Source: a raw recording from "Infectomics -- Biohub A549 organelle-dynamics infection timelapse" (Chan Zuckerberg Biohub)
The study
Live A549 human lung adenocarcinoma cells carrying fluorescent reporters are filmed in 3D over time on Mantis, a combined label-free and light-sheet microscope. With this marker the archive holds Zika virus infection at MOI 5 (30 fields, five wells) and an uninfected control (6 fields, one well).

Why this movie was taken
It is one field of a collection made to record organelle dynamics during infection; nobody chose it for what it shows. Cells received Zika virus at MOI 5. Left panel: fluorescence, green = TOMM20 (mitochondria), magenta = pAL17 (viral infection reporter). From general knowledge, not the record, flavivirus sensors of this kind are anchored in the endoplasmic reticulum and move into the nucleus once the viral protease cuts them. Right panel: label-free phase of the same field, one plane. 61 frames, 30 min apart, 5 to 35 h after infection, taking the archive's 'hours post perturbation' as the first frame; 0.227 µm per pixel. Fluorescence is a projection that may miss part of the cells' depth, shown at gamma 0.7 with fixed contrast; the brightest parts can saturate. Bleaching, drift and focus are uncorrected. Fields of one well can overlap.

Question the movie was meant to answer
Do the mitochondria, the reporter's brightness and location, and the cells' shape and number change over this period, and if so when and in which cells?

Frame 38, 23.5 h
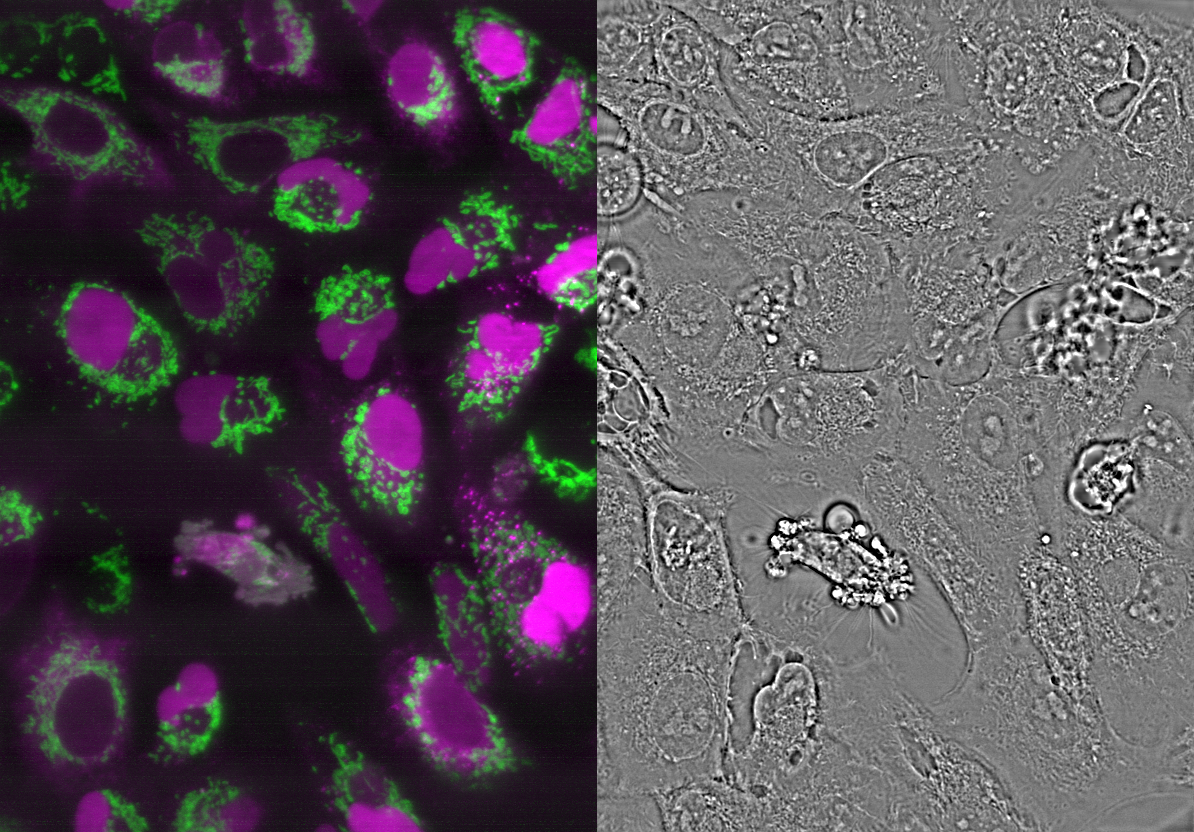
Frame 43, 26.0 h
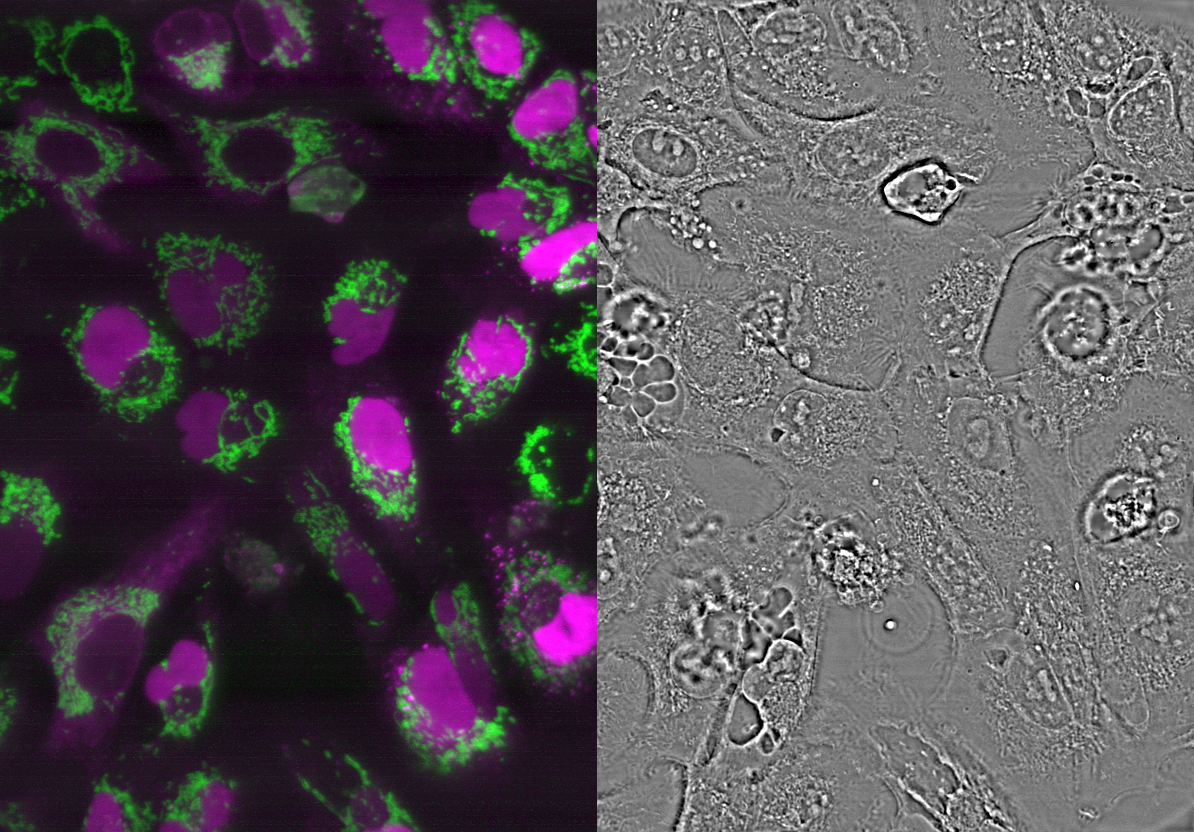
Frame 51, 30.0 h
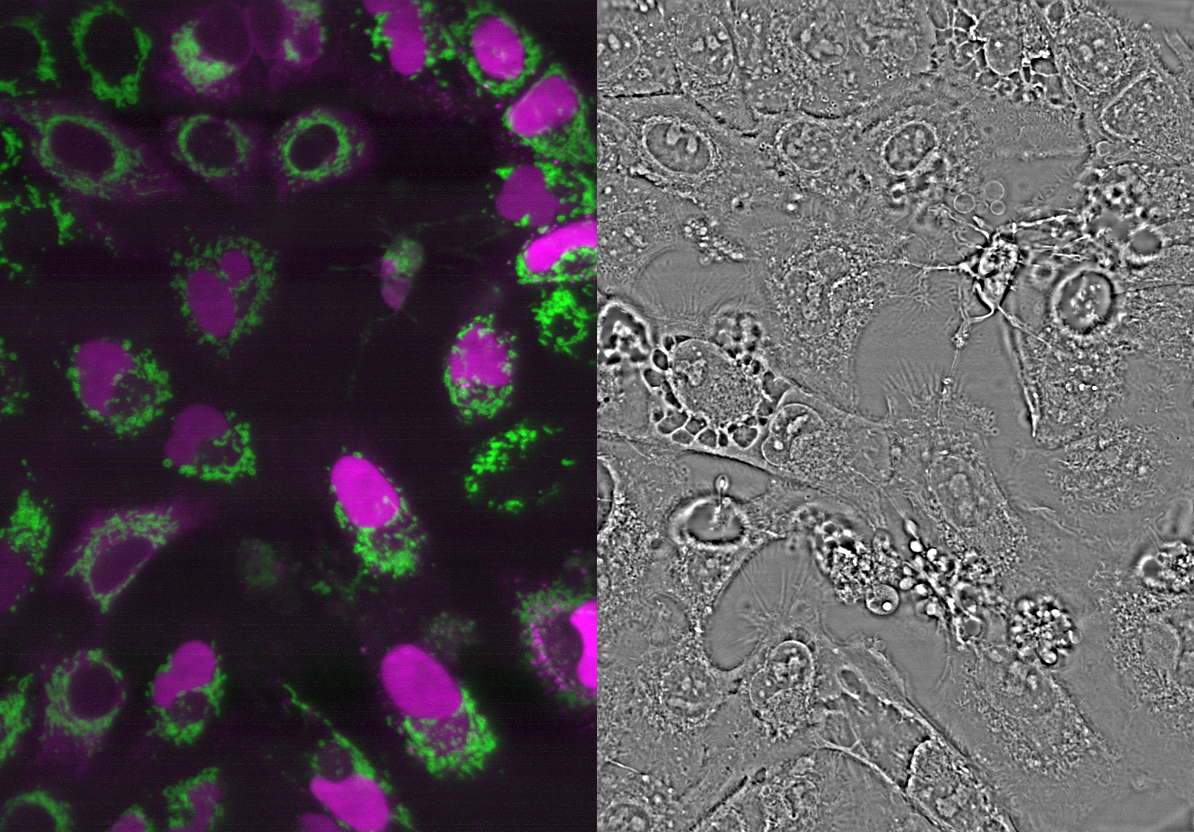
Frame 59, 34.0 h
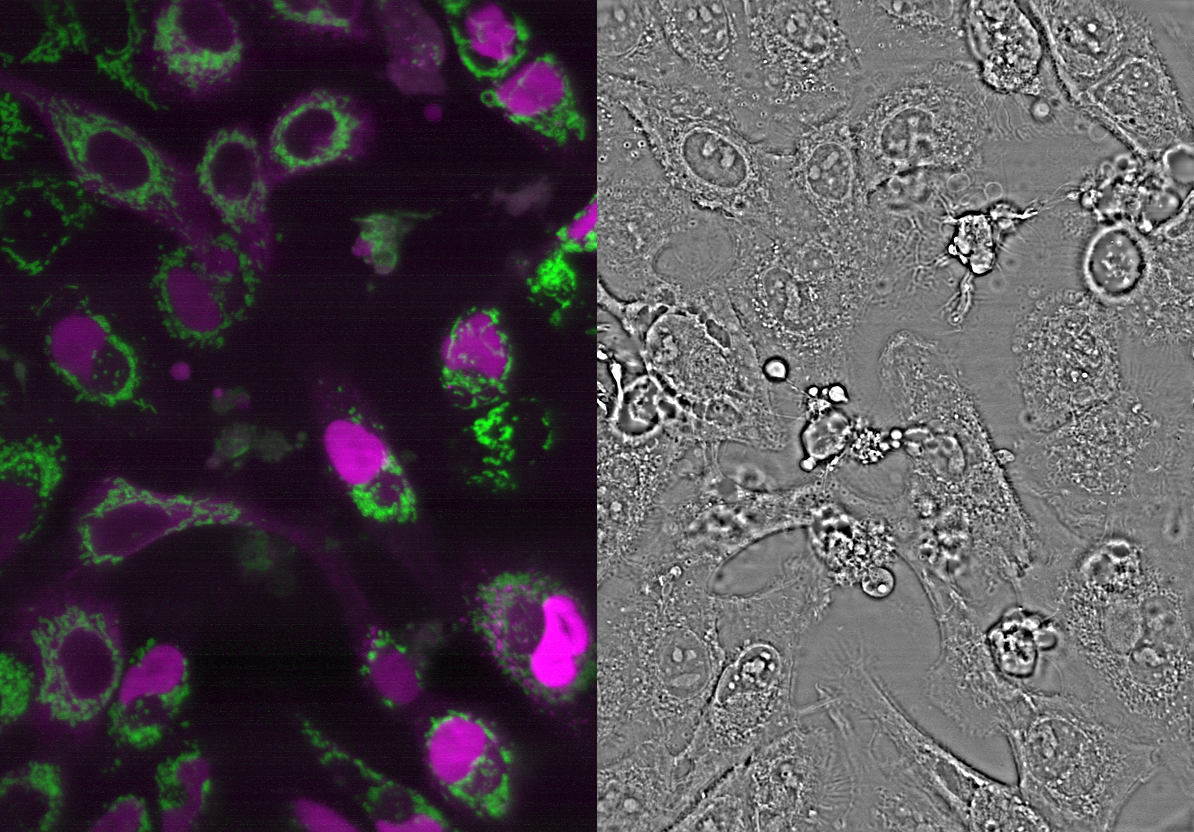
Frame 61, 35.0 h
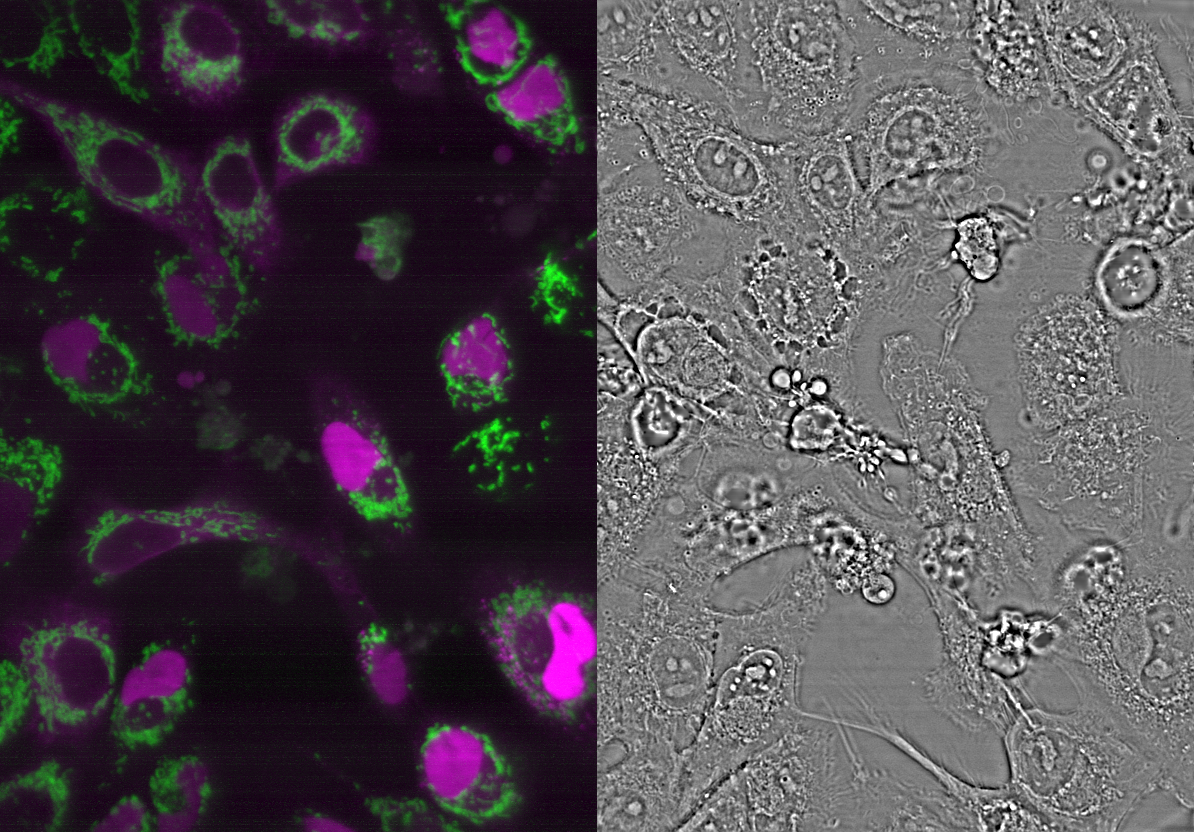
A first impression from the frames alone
A zone-bearing cell divides with strongly unequal sharing of mitochondria. Frames: the nucleus is intact at 30.5 h, its pAL17 spreads through the rounding cell by 31.5 h while mitochondria stay on one side, and by 33-34 h one larger daughter has most mitochondria and a clear zone while the smaller keeps few. Earlier dividing cells scattered their mitochondria before furrowing. Inference: a bulky or cage-bound viral compartment may persist through mitosis and be inherited mainly by one daughter, which could leave a sister with less viral machinery. Projection overlap could exaggerate the inequality.

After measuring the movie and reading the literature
Infected cell divides unevenly; one daughter keeps the compartment
In one Zika-infected lung cell that divided while carrying a compact, mitochondria-wrapped zone beside its nucleus, the larger of two unequal daughters received the zone and about three quarters of the mitochondria; why is untested.

Viral identity, a cage, true 3D volumes and repeats are all untested here; what follows rests on one zone-bearing division (1 of 1 found).

That division is real. Until 31.0 h the mother has a bright, virus-activated nucleus beside a smooth, dim reporter zone cupped by mitochondria, which forms from about 25 h. At 31.5 h the nuclear reporter spreads; by 32.5 h there are two daughters, confirmed in phase. The larger keeps the zone beside its new nucleus; the smaller has a thin set of mitochondria.

The smaller daughter holds 23-27% of TOMM20 in six of six frames. The same measurement gives 45% (minimum 37%) in 14 uninfected divisions, none as unequal, and 42% in 17 other infected ones. The controls are one well with overlapping fields.

Two findings narrow the interpretation. First, the cell was cut unequally: at frame 56 the small daughter has 29% of body area and 28% of the reporter. Mitochondria largely follow size there. Later ratios conflict, higher per area in the heir but lower per reporter, so an extra retention effect is neither shown nor excluded. Second, one of the 17 other infected divisions, in well A3 and with no visible zone, also split mitochondria about 3:1; they were already heaped on one side. Inequality is not specific to a zone.

The zone itself is the stronger part. In mitosis a round patch keeps more reporter than the rest of the cell, stays mitochondria-rimmed, and goes to one daughter. Afterwards nuclear reporter there is 2.8 times its sister's. Two bright infected pairs in this movie differ by under 1.2, but two dimmer zone-free infected pairs reach 1.7 and 2.3, so this only suggests unequal protease activity.

The nearest paper opened is PMC13288479: in A549, Zika replication vesicles gather in a vimentin cage by 30 h with aggresome features, and mitochondria join them in West Nile infection. PMC1750924 shows aggresomes passing to one daughter. What is left as new is a single live example joining the two; the passages read and my searches did not show it for a flavivirus. The record has no paper.

The projection could distort the numbers: it may miss depth, and the mother's total TOMM20 fell by a quarter as it rounded. It is unlikely to create a 3:1 ratio lasting 2.5 h, with size difference also visible in phase. Outlines were hand-placed, and a blebbing neighbour pressed on the small daughter. Whether the zone moved the cleavage plane is inference. The test is to collect zone-bearing divisions across all 30 infected fields, normalise mitochondria to 3D cell volume, and stain sisters for viral RNA, NS3 and vimentin.

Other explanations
Not exclusive; probabilities are of a main contribution.
1. Selective retention of mitochondria at the zone. For: they cup it in frames 54-55; TOMM20 per cell pixel is 1.28-1.85-fold higher in the heir. Against: frame-56 TOMM20 share 0.24 is near the size share 0.28-0.29; TOMM20 per pAL17 reverses by 59-61. 25%.
2. Off-centre cleavage from crowding or poor rounding, zone incidental. For: pear-shaped attached mother against a dying cell. Not excluded. 40%.
3. Pre-mitotic mitochondrial polarity without a zone. For: R3 had mitochondria heaped on one side for hours and split them 3:1 between daughters with similar pAL17 (0.57). 30%.
4. Projection or focus. Against: 3:1 over six frames, phase agrees on size. For: mother's total TOMM20 fell from 1467 to 1097 (frames 53-55) as it rounded, so depth is not fully captured. 15%.
5. Ordinary variation. Against: below 14 of 14 uninfected divisions. For: one control well; R3 similar. 20%.

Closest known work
Nearest: PMC13288479 (opened, passages): West Nile and Zika infection of A549 and neural progenitors; replication vesicles cluster at the MTOC in a vimentin cage by 30 hpi; MitoTracker (West Nile) condenses with them. Same cell line and virus; fixed cells. No inheritance through mitosis in the passages read; altered daughter cells only speculated on.
PMC1750924 (opened, passages): caged polyglutamine aggresomes pass to one daughter, filmed live. Same principle; no virus, no mitochondrial sharing in passages read.
What is left as new: one live example of a Zika-cell zone passing to one daughter.
PMC10754076 (opened, passages): flavivirus perinuclear main replication compartments, live; no mitotic fate in passages found.
PMC5180086 (opened, passages): Zika causes abnormal mitoses in neural progenitors; no compartment sharing in passages found.
PMC12706016 (not opened, abstract): unequal mitochondrial sharing predicts fate in chick neural progenitors.
PMC12968617 (not opened, abstract): vimentin cage in dengue and Zika.

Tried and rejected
D12 dropped: the supposed sister was already a separate interphase cell. Silhouette sizes at frames 57-61 rejected: they fill the hand-placed circles. Q2 inequality was partly focus. The rise in the heir's total pAL17 (1379 to 2057, frames 57-61; sister 591 to 568) is not taken as new cleavage: the mother's projected total fell when its nucleus dispersed (2827 to 1660), so totals depend on where the protein sits. Nuclear ratios reach 1.70 and 2.29 in zone-free infected pairs (R4, Q7), so 2.8 is suggestive only.

